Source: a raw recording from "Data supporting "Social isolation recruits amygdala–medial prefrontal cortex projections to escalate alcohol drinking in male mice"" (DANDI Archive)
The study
The authors image neurons of the basolateral amygdala (BLA) or medial prefrontal cortex in male mice, before or during social isolation, in a cued two-bottle drinking task and a resident-intruder task. They ask how isolation and the amygdala-prefrontal pathway affect alcohol drinking and neural responses to alcohol and social contact.

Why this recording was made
It is one trial (4 of 30) from a pre-isolation session offering 15% alcohol and water, in freely moving mouse Cohort16-M1-3; it was not chosen for what it shows. BLA neurons carry GCaMP7f, which brightens when a neuron is active, viewed by one-photon miniscope through a GRIN lens. Left: background-filtered fluorescence. Right: each pixel minus its 25th percentile in the clip (a difference, not dF/F). The clip covers 0 to 59.7 s in 200 frames, about 0.3 s apart, each averaging 3 raw frames. Cue light at 9.8 s, signalling about a minute of access; water licks 13.0-13.6 s (2); alcohol licks 49.3-49.4 s (2) and 51.5-52.3 s (2). Scale not recorded; no motion or bleaching correction was made for this clip; the view may be rotated or mirrored.

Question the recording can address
Does the activity of any BLA cells change around the cue or the licks, and if so, where and when?

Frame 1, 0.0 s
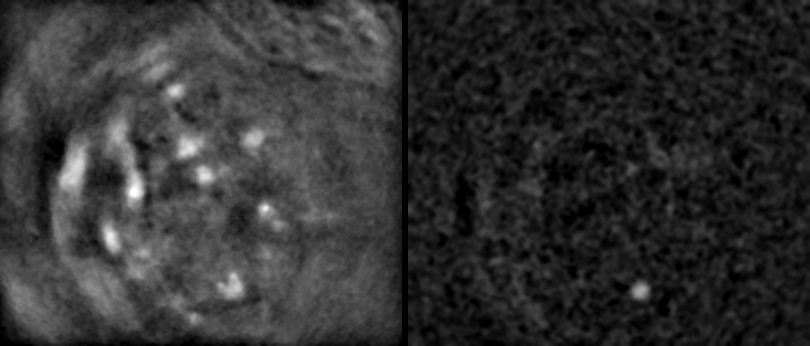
The basolateral amygdala holds mostly glutamatergic principal neurons, kept in check by local GABAergic interneurons. In other work these cells learn what cues and tastes predict, and drive prefrontal, striatal and central amygdala targets according to value or threat. Firing usually involves a small, changing subset of cells. Spikes open voltage-gated calcium channels, and GCaMP7f brightens as it binds the incoming calcium, then fades over roughly a second as calcium is cleared, so each flash reports a recent burst rather than single spikes. This trial asks whether any cells respond to a light announcing access, or to later contact with water and alcohol.

Nearly ten seconds before the cue, the population is mostly quiet. About half a dozen compact bodies, probably somata, glow in the filtered view but almost vanish once each pixel's low level is subtracted; their light is therefore mainly steady, from resting calcium and indicator abundance. The elongated bright bands on one flank are more likely tissue or vessel borders than cells. One neuron stands out: within a notched bright cluster, a single soma-sized spot is clearly above its own low level. It is active with no cue or lick, so this is probably ongoing activity, and its onset precedes the clip.

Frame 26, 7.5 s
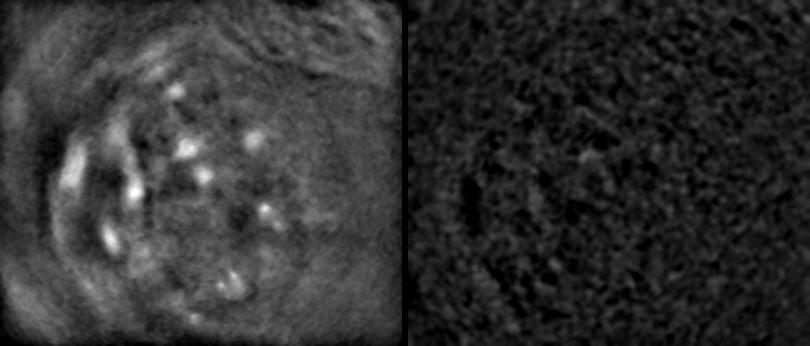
The active neuron has fallen silent and cleared its calcium. Its signal halves in about 0.6 s and is near its floor by 1.2 s; a trace at 1.8-2.1 s, about a third as bright, is at most a few more spikes, and the cell is then silent through 7.5 s, while dimmer neighbours in the same notched cluster keep their steady glow. A loss this quick fits the tail of a short burst: once spiking stops, pumps and exchangers extrude calcium, buffers bind the rest, and GCaMP7f releases its own. Bleaching would not dim one soma so selectively. This supports the earlier reading of brief, ongoing activity, though what drove it is unknown.

No other cell fires clearly, so the visible population stays near its floor just over two seconds before the cue, giving a quiet baseline for judging any response. A faint smear at 6.3 and 7.5 s lies along the edge of a steadily bright soma; with no motion correction, slight tissue shift is likelier than a calcium rise.

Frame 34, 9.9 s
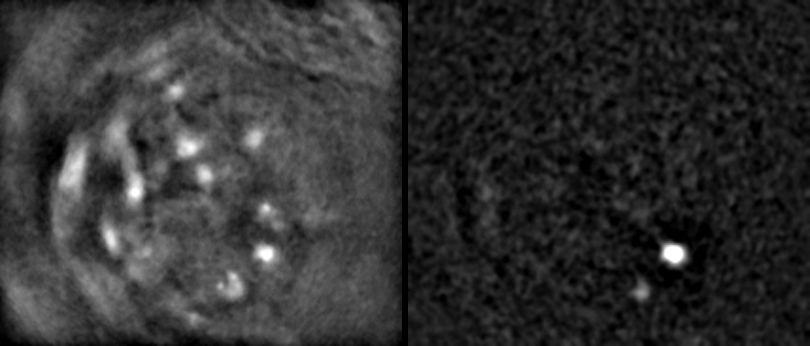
A neuron that had been indistinguishable from background now fires strongly, almost at the moment the cue light comes on. At 9.6 s its position, just beyond a steadily glowing pair of bodies, is dark; by 9.9 s it is the strongest signal in the subtracted view. So large a calcium rise within one sampling step suggests a burst of spikes rather than slow drift, and low resting calcium probably kept the cell hidden until then. In other work, sensory input through thalamus and cortex reaches BLA neurons fast enough for a cue response, but one trial cannot exclude coincidence or a response to movement.

A second cell, in the notched cluster, behaves differently. It is the soma that was active at the start. It flashes clearly at 8.1 s, fades by 8.7 s, fires again to a second peak at 9.3-9.6 s and is already falling at 9.9 s, so its activity began well over a second before the light and cannot be cue-evoked. The other visible cells do not change clearly, so any early cue response here is sparse.

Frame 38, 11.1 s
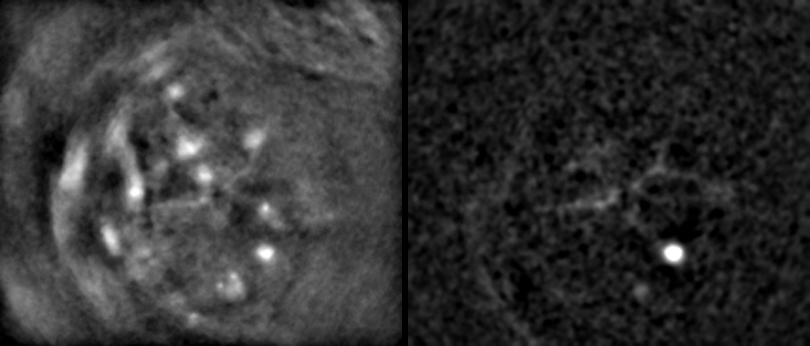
The neuron that lit up at the cue stays strongly active for at least 1.2 s. The unclipped flanks of its spot peak at 10.2 s, drop by about a quarter at 10.5 s, then change little and still hold about 70% of the peak at 11.1 s. A single short burst would be expected to fade further by now, so the cell is probably still spiking or clearing a large calcium load. The cell in the notched cluster falls to about a third of its peak by 10.8 s and is slightly brighter at 11.1 s, still with no clear tie to the cue.

Something new appears between 10.8 and 11.1 s: thin, branching processes light up together across the centre of the field, well away from the active soma. Their shape suggests dendrites, probably of a neuron whose soma is dim or out of focus, filled with calcium by back-propagating spikes or dendritic spikes. The compact somata hold their places to within about a hundredth of their width, which rules out a sideways shift as the main cause, but a small focus change could also expose fine processes. The outer flank band brightens in the same frames, so the two may share a cause. If this is activity, it begins about a second after the light.

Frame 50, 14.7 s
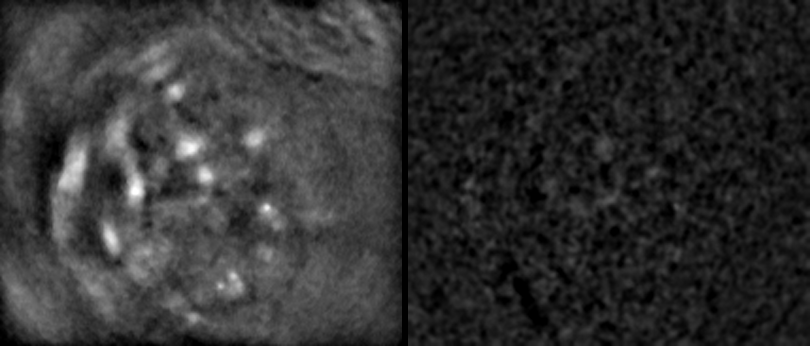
The cue-time neuron has stopped firing strongly and is clearing its calcium. Its signal is falling by 11.4 s, is faint by 13.5 s and is all but gone by 14.7 s. This smooth fall over about three seconds fits extrusion and unbinding after a strong burst, perhaps with a few trailing spikes. It began before the water licks, so drinking did not end it.

The notched-cluster cell fires again. Its rise is already clear at 12.6 s, before the first water lick at 13.0 s, peaks at 12.9 s and is fading by 13.5 s. Contact with water therefore cannot have started it; approach could be involved, but its earlier flashes make chance as likely. No other soma clearly brightens with the water licks.

The branching processes peak near 11.4 s and decay gradually, losing about half their signal in three seconds and leaving a trace. An abrupt rise and slow fall suit dendritic calcium, and one faint branch points toward the cue-time soma. The steady somata barely move meanwhile, so a sideways shift does not explain it. However, the flank bands change in the same frames, so a focus change or a wider neuropil signal cannot be excluded.

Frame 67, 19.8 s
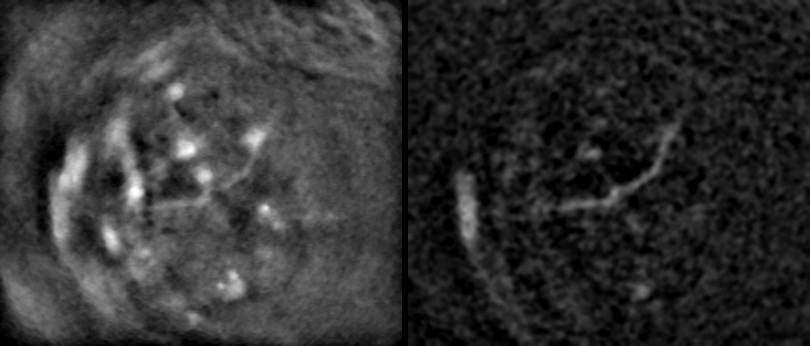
The notched-cluster neuron fires again with no cue or lick. Its spot is clear by 15.9 s, builds to a peak near 17.1 s and is nearly gone by 18.9 s, as several groups of spikes over more than a second would produce, followed by calcium clearance. It has now flashed repeatedly, before, during and after drinking, so its rise near the water licks looks more like intermittent ongoing firing than a lick response. A moderate signal, about half its peak, returns by 19.8 s.

The long process lights up again within one sampling step at 16.2 s, decays by about half over the next three seconds, then jumps once more at 19.8 s. Abrupt rises with slow decays, while the steady somata stay put to within about a hundredth of their width, fit calcium entering a labelled dendrite better than tissue shift. The edge of the flank band steps up at the same moments, so the two share a cause, perhaps fibres active together or a brief focus change; the band does not decay with the process.

At 18.0-18.3 s a soma-sized patch brightens where the long process ends, beside a steadily glowing body, and fades over about a second. With no shift at that moment, a small calcium rise in a neuron there is the likeliest reading. The process keeps decaying through it.

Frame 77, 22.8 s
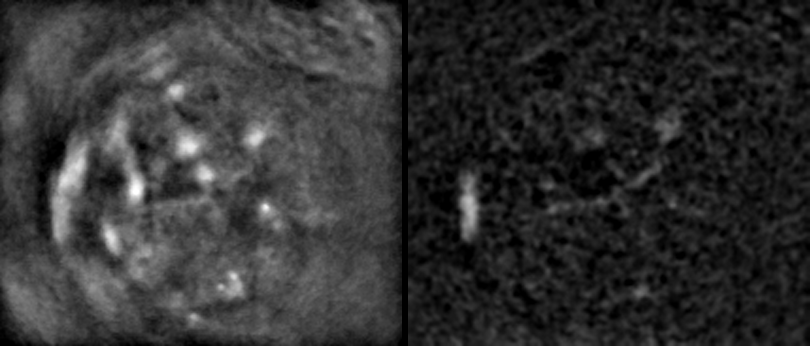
The notched-cluster neuron keeps firing on and off with no cue or lick. Its calcium never clears fully from 20.1 s onward: it sits at roughly half its earlier peak through 21.3 s, rises at 21.6-21.9 s and is weaker again by 22.8 s, as a few spikes at a time would produce. That fits its intermittent ongoing activity. The cue-time neuron stays silent, so no visible soma shows strong firing sustained through the access period.

The branching process peaks at 20.4 s, when a side branch also stands out, then loses half its signal in about two seconds. One end runs up to the soma that brightened slightly at 18.0 s, so it may be that cell's dendrite, but the soma rises only slightly with it; a weak rise of its own begins at 22.8 s, as the process fades. Calcium confined largely to a dendrite, or a dendrite of another cell, would explain this. The main flank band and other faint lines on the flank brighten with the process but the band stays bright as it fades, so their causes only partly overlap. Steady somata move by only a few hundredths of their width, which makes sideways shift an unlikely source, though a focus change may contribute.

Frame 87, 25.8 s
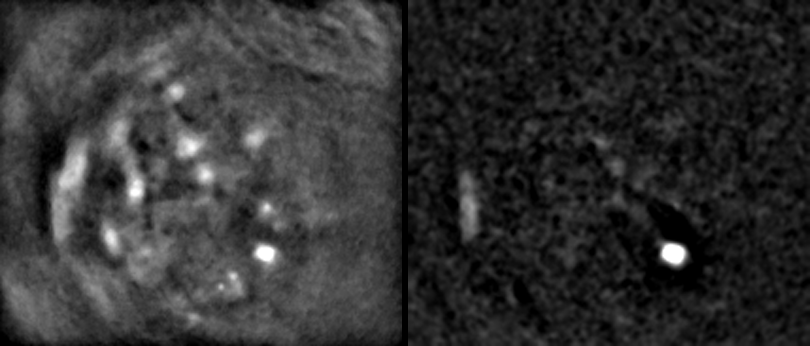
A neuron fires a powerful burst with no cue or lick to explain it. Its soma is dark at 25.2 s and by 25.5 s already outshines every other cell, peaking at 25.8 s, so calcium rose within one sampling step. Its spot coincides with that of the cue-time neuron to within a small fraction of a soma, so this is almost certainly the same cell firing again. Its flash at the light therefore looks less specific to the cue, though a cell can both respond to a cue and fire spontaneously. The dark surround is best read as a background-filter effect, not inhibition of its neighbours. Faint patches leading away from it could be a dendrite or a tissue shift.

Earlier, the soma at the end of the branching process fires a clear event of its own: it brightens abruptly at 23.1 s and has faded by about 24.9 s, with a half-decay near 1.6 s. The steady somata shift slightly then, but by far too little to produce a rise of this size. The process does not brighten with it and is nearly gone by 25 s, so soma and process are active at different times.

A faint oblique patch also appears near the far margin from about 24 s, perhaps an out-of-focus cell.

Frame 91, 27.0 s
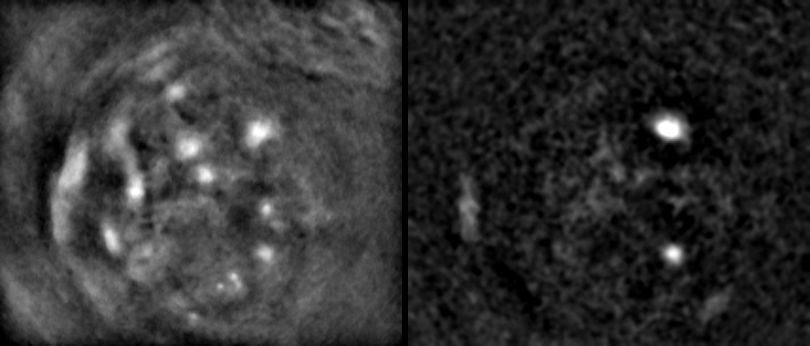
The neuron at the end of the branching process now bursts much more strongly while the first clears its calcium. This far-side soma, which fired a smaller event at 23.1 s, shows no rise at 26.4 s, is moderately bright at 26.7 s and strong by 27.0 s. Such a stepwise rise suggests spikes continuing over several hundred milliseconds. Its peak lies at the same spot as at 23.1 s and about half a soma away from the steady glow, so the source is probably a cell overlapping the steadily bright body. A dark surround appears around it too, supporting the background-filter reading. The branching process again does not brighten with it.

The cue-time neuron fades smoothly from 25.8 s. Its unclipped signal is below half its peak by 26.7 s, 0.9 s later, whereas after the light it still held about 70% at the same delay, so this burst was probably shorter, or left less calcium to clear.

The two bursts start 1.2 s apart with no cue or lick. One such sequence cannot show that the cells are connected; it could reflect unrecorded behaviour, shared input or chance.

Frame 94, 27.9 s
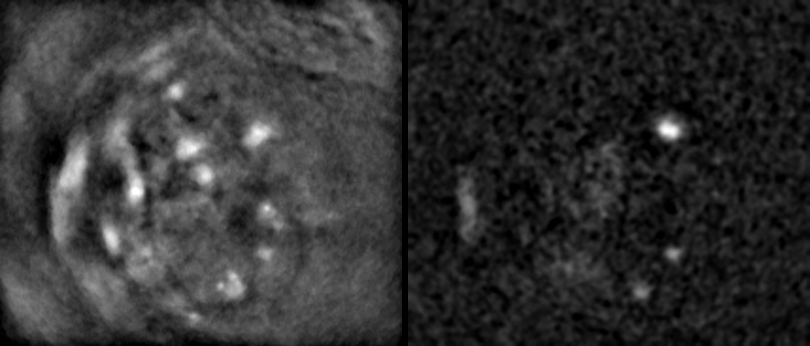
The three recently active neurons are now at different stages of their calcium cycle. The second neuron has probably stopped firing strongly and begun clearing its calcium: its signal is near its maximum through 27.3 s, then shrinks and dims, but remains the strongest at 27.9 s. A larger calcium load or a few trailing spikes could explain the slow start, and display clipping may hide the earliest decline. The probable cue-time neuron is further along, continuing its smooth fall to a faint trace, about two seconds after its burst.

The notched-cluster neuron adds another small event, appearing by 27.3 s, peaking near 27.6 s and already weaker at 27.9 s, as a few spikes would produce. Three cells have therefore fired within about two seconds with no cue or lick. Because this one flashes so often, its joining the sequence could easily be chance. The faint central haze has no cell shape and may be out-of-focus neuropil or residual background.

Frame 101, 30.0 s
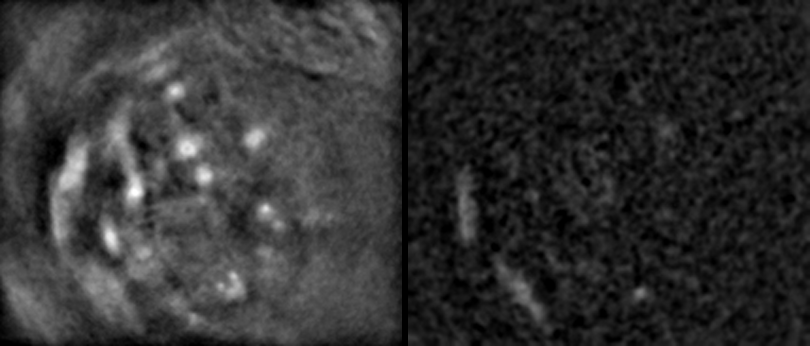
The second neuron completes its recovery, clearing its calcium without another clear burst. Its signal falls steadily from 27.9 s, is weak by 29.4 s and almost gone by 30.0 s, about three seconds after its peak, much like the cue-time neuron's decay after the light. As the flash fades, the steady glow left behind is rounder and sits slightly to one side of where the flash peaked, which modestly favours an overlapping neighbour as the source. The probable cue-time neuron loses its last trace by 28.8 s, so the paired bursts do not repeat here.

The notched-cluster neuron nearly fades out by 28.8 s, then fires again by 29.4 s and is already declining at 29.7-30.0 s, keeping up its intermittent firing with no cue or lick.

An oblique band on the flank brightens by 28.5 s and persists. Its elongated shape and lack of decay suggest tissue or vessel shift, or altered blood absorption, rather than spiking. The central haze also subsides.

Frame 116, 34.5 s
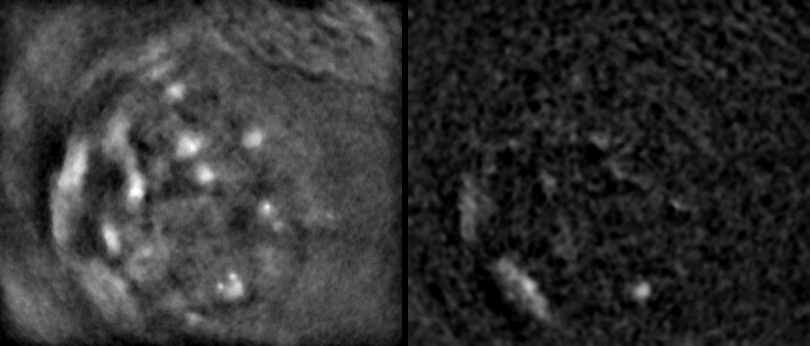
The sampled BLA population falls quiet for about three seconds, then the notched-cluster neuron fires again. Its previous flash is gone by 30.6 s and its calcium stays low through 33.9 s. A compact spot returns at 34.2 s and is stronger at 34.5 s than at 30.0 s, so a fresh burst began within the last half second. No cue or lick accompanies it, which again fits intermittent ongoing activity. The cue-time neuron and the second burster stay silent, so access to the bottles alone is not holding any visible neuron in sustained firing.

Thin edges also appear at 34.5 s beside several steady somata and in the centre, and the somata move by a few hundredths of their width, so the tissue has shifted slightly. So small a shift could not produce the notched-cluster flash, and its round, soma-like shape also favours calcium. The branching process does not reappear with this shift.

The oblique flank band holds a plateau to about 32 s, rises further to 33.0-33.9 s and then begins to ease. That is too slow and sustained for a burst, and supports tissue or focus drift, or a slow change in blood absorption.

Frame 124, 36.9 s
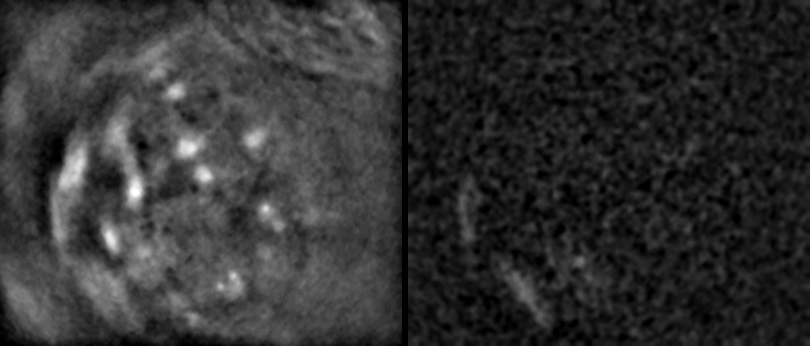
The notched-cluster neuron fires again before its calcium has cleared, then falls silent. Its signal fluctuates between 34.5 and 35.4 s, dipping by about a quarter and recovering, is high again at 35.7 s, is fading by 36.0 s and is gone by 36.6 s. Small groups of spikes on partly cleared calcium would produce this, and the thin edges have already gone by 35.7 s, so a tissue shift is unlikely to explain that last rise. There is again no cue or lick, and the two strong bursters stay silent.

The edges beside the steady somata persist through 35.1 s and vanish together by 35.4 s, as expected if the tissue moved briefly and settled back. The oblique flank band goes on declining slowly through the shift, so its earlier rise is partly reversible. This still suits slow movement, focus or blood absorption better than spiking.

By 36.6-36.9 s a faint haze with one small brighter point appears between the band and the notched cluster. It could be weak neuropil or cell activity, but is too dim to call.

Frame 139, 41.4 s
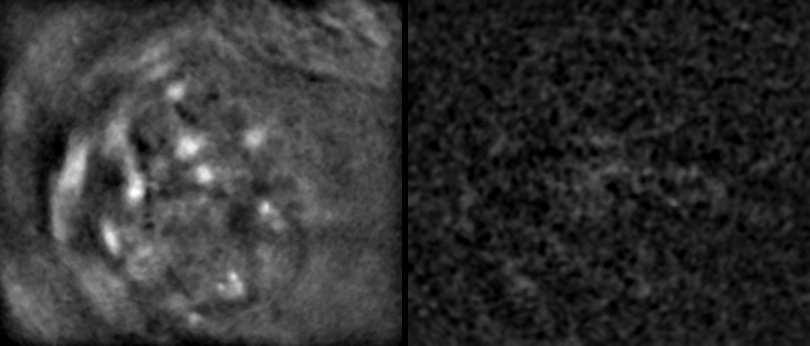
The notched-cluster neuron fires again after about three seconds with no clear signal. Its calcium is up by 39.9 s, well above that by 40.8 s and almost cleared by 41.4 s. The further rise suggests added spikes, and the quick loss a small calcium load. It comes about eight seconds before alcohol contact, continuing the intermittent firing.

A second cell probably joins weakly. A steadily glowing soma with a dimmer close neighbour shows a trace at 39.0 s and a compact spot at 39.9 s, mostly gone by 40.8 s. A few spikes would explain this, though the spot lies on a steady body, so a slight shift could contribute. Neither cell shows the intensity of the two large bursts.

The oblique flank band fades almost to its floor, completing a slow, reversible change that suits tissue position, focus or blood absorption. The earlier faint haze disperses without forming a cell. A diffuse central haze and thin lines appear by 40.8-41.4 s, probably another focus shift or neuropil signal.

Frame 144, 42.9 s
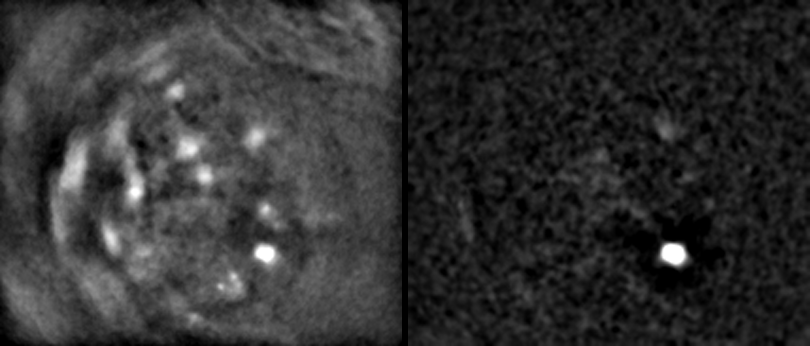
Two neurons fire one after the other, about six to eight seconds before alcohol contact. A steadily glowing soma on the far side of the field, probably the second burster, is silent at 41.4 s, strong at 41.7-42.0 s and faint by 42.9 s. It clears its calcium in about a second, much faster than after its large burst near 27 s, so it probably fired fewer spikes. Its neighbours hold their places, making tissue shift an unlikely cause.

The probable cue-time neuron then shows a trace at 42.6 s and by 42.9 s is the brightest cell in the field, again with a filter-related dark surround. The 0.3 s jump suggests an intense burst. This third large burst, like the second, has no cue or lick, further weakening a cue-specific reading, although approach to the bottle is possible. The order is reversed from 25.8-27.0 s, which argues against a fixed sequence between these cells. The notched-cluster neuron stays silent.

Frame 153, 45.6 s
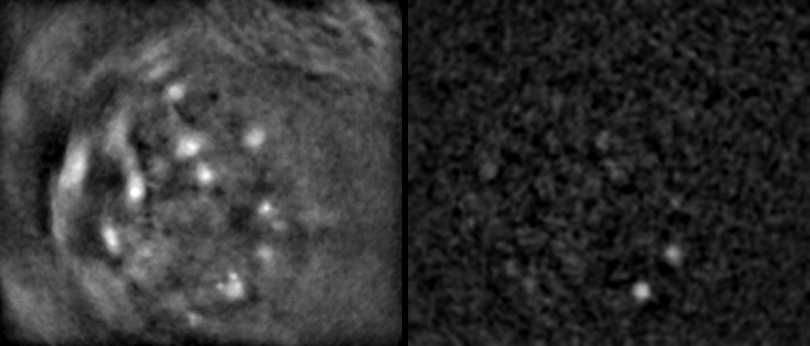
The cue-time neuron has ended its burst and is clearing its calcium several seconds before alcohol contact. Its signal stays near maximum through 43.2 s, falls smoothly from 43.5 s and is faint by 45.6 s. At 45.0 s, about two seconds after peaking, its unclipped signal is still just over a quarter of the peak, whereas after the 25.8 s peak it was about a sixth at the same delay. This burst therefore probably had somewhat more spikes or a few trailing ones. The dark surround shrinks along with the flash, again as expected of the background filter rather than inhibition.

The notched-cluster neuron fires twice during this decay. It is silent at 43.5 s, clear at 43.8 s, about half as bright from 44.4 to 45.0 s, and strong again from 45.3 s, probably from fresh spikes. This continues its intermittent firing, with no lick for nearly four more seconds. The second burster is close to its floor by 44.4 s and does not fire again.

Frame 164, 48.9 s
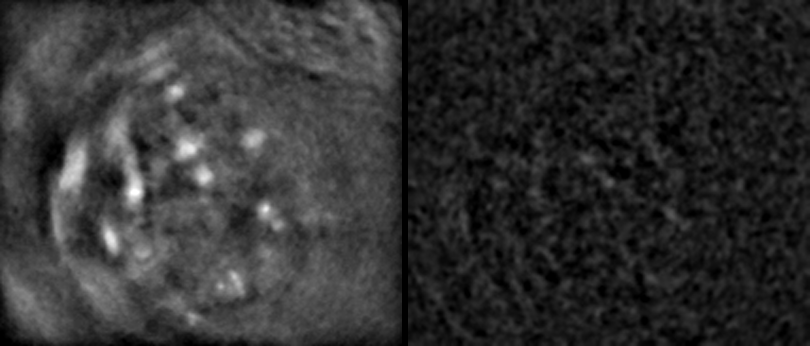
The visible BLA population returns to its floor just before the mouse reaches the alcohol, with no sign of firing building up toward the lick. The probable cue-time neuron finishes clearing its calcium, down to a trace at 46.2 s and gone by 46.8 s, nearly four seconds after its burst began. The notched-cluster neuron stays bright through 46.2 s, then loses almost all its signal by 46.8 s, so it probably fired only a small group of spikes. Traces at 47.4-47.7 s could be a spike or two but are close to the noise, and the cell is silent by 48.3 s.

At 48.9 s, about 0.4 s before the first alcohol lick, faint streaks appear beside several steady somata together. They look like the earlier edge signals, so slight tissue movement, perhaps as the mouse moves to the spout, is likelier than firing. This quiet second or so gives a clean baseline for the licks, though dim or out-of-focus cells could still be active.

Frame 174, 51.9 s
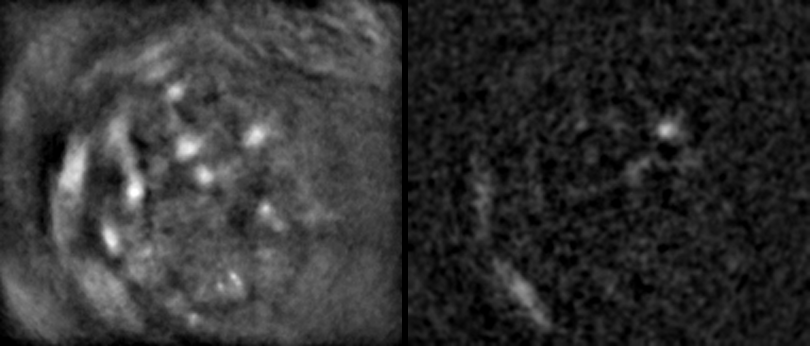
The first alcohol contact draws no clear response from the visible BLA cells. Every soma stays near its floor through 51.3 s; the only hint is a weak one-frame flicker on the close pair at 49.5 s, just after those licks, too small to call. With the second pair of licks, one neuron fires. The far-side soma that burst at 27.0 and 41.7 s is silent at 51.6 s and clearly brighter at 51.9 s, so its calcium rose about half a second after the first lick of this pair, at 51.5 s. The cue-time and notched-cluster neurons stay quiet.

The timing suits a response to licking, taste or approach. The same licks may also move the tissue: both flank bands brighten by 51.9 s, the oblique one faintly from 51.3 s, before these licks, and a faint patch appears along the course of the central process. But the new signal sits exactly where this cell's earlier bursts did, beside the steady glow rather than on it, and the steady somata move by only about a hundredth of their width, so a real calcium rise is much the likelier reading. This cell has burst before without licks, so chance remains possible.

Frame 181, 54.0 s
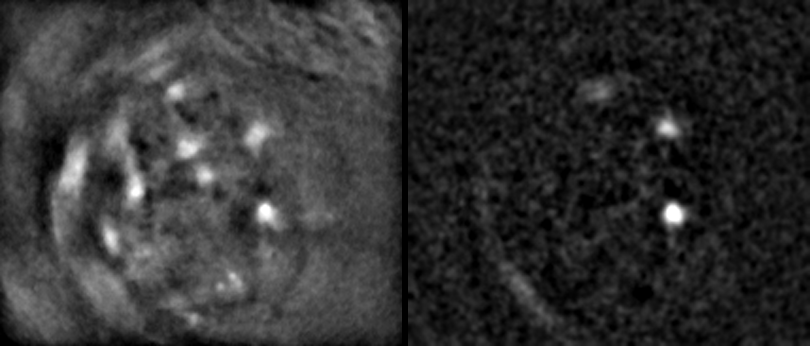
The far-side soma fires a strong burst with the second pair of alcohol licks. Its signal grows from 51.9 s to a peak at 52.5 s, stays near maximum through 53.1 s and has fallen by about a third at 54.0 s, as spikes over several hundred milliseconds followed by calcium clearance would produce. The faint patch along the central process is gone by 52.8 s while the soma is still near maximum, and the decay is that of calcium, so tissue shift is not the cause. Licking, taste or smell could drive it; swallowed alcohol would need much longer to reach the brain. It stayed silent at the first licks and has burst without any, so one trial cannot show a lick response.

A different neuron then bursts, dark at 53.7 s and the brightest at 54.0 s, about 1.7 s after licking ends. It lies at the brighter soma of a close pair, probably the one that fired weakly at 39.9 s. A dim, broad patch beside another steady soma rises in the same sampling step and may be an out-of-focus cell; shared input, unrecorded behaviour or chance could align them. The notched-cluster neuron stays silent.

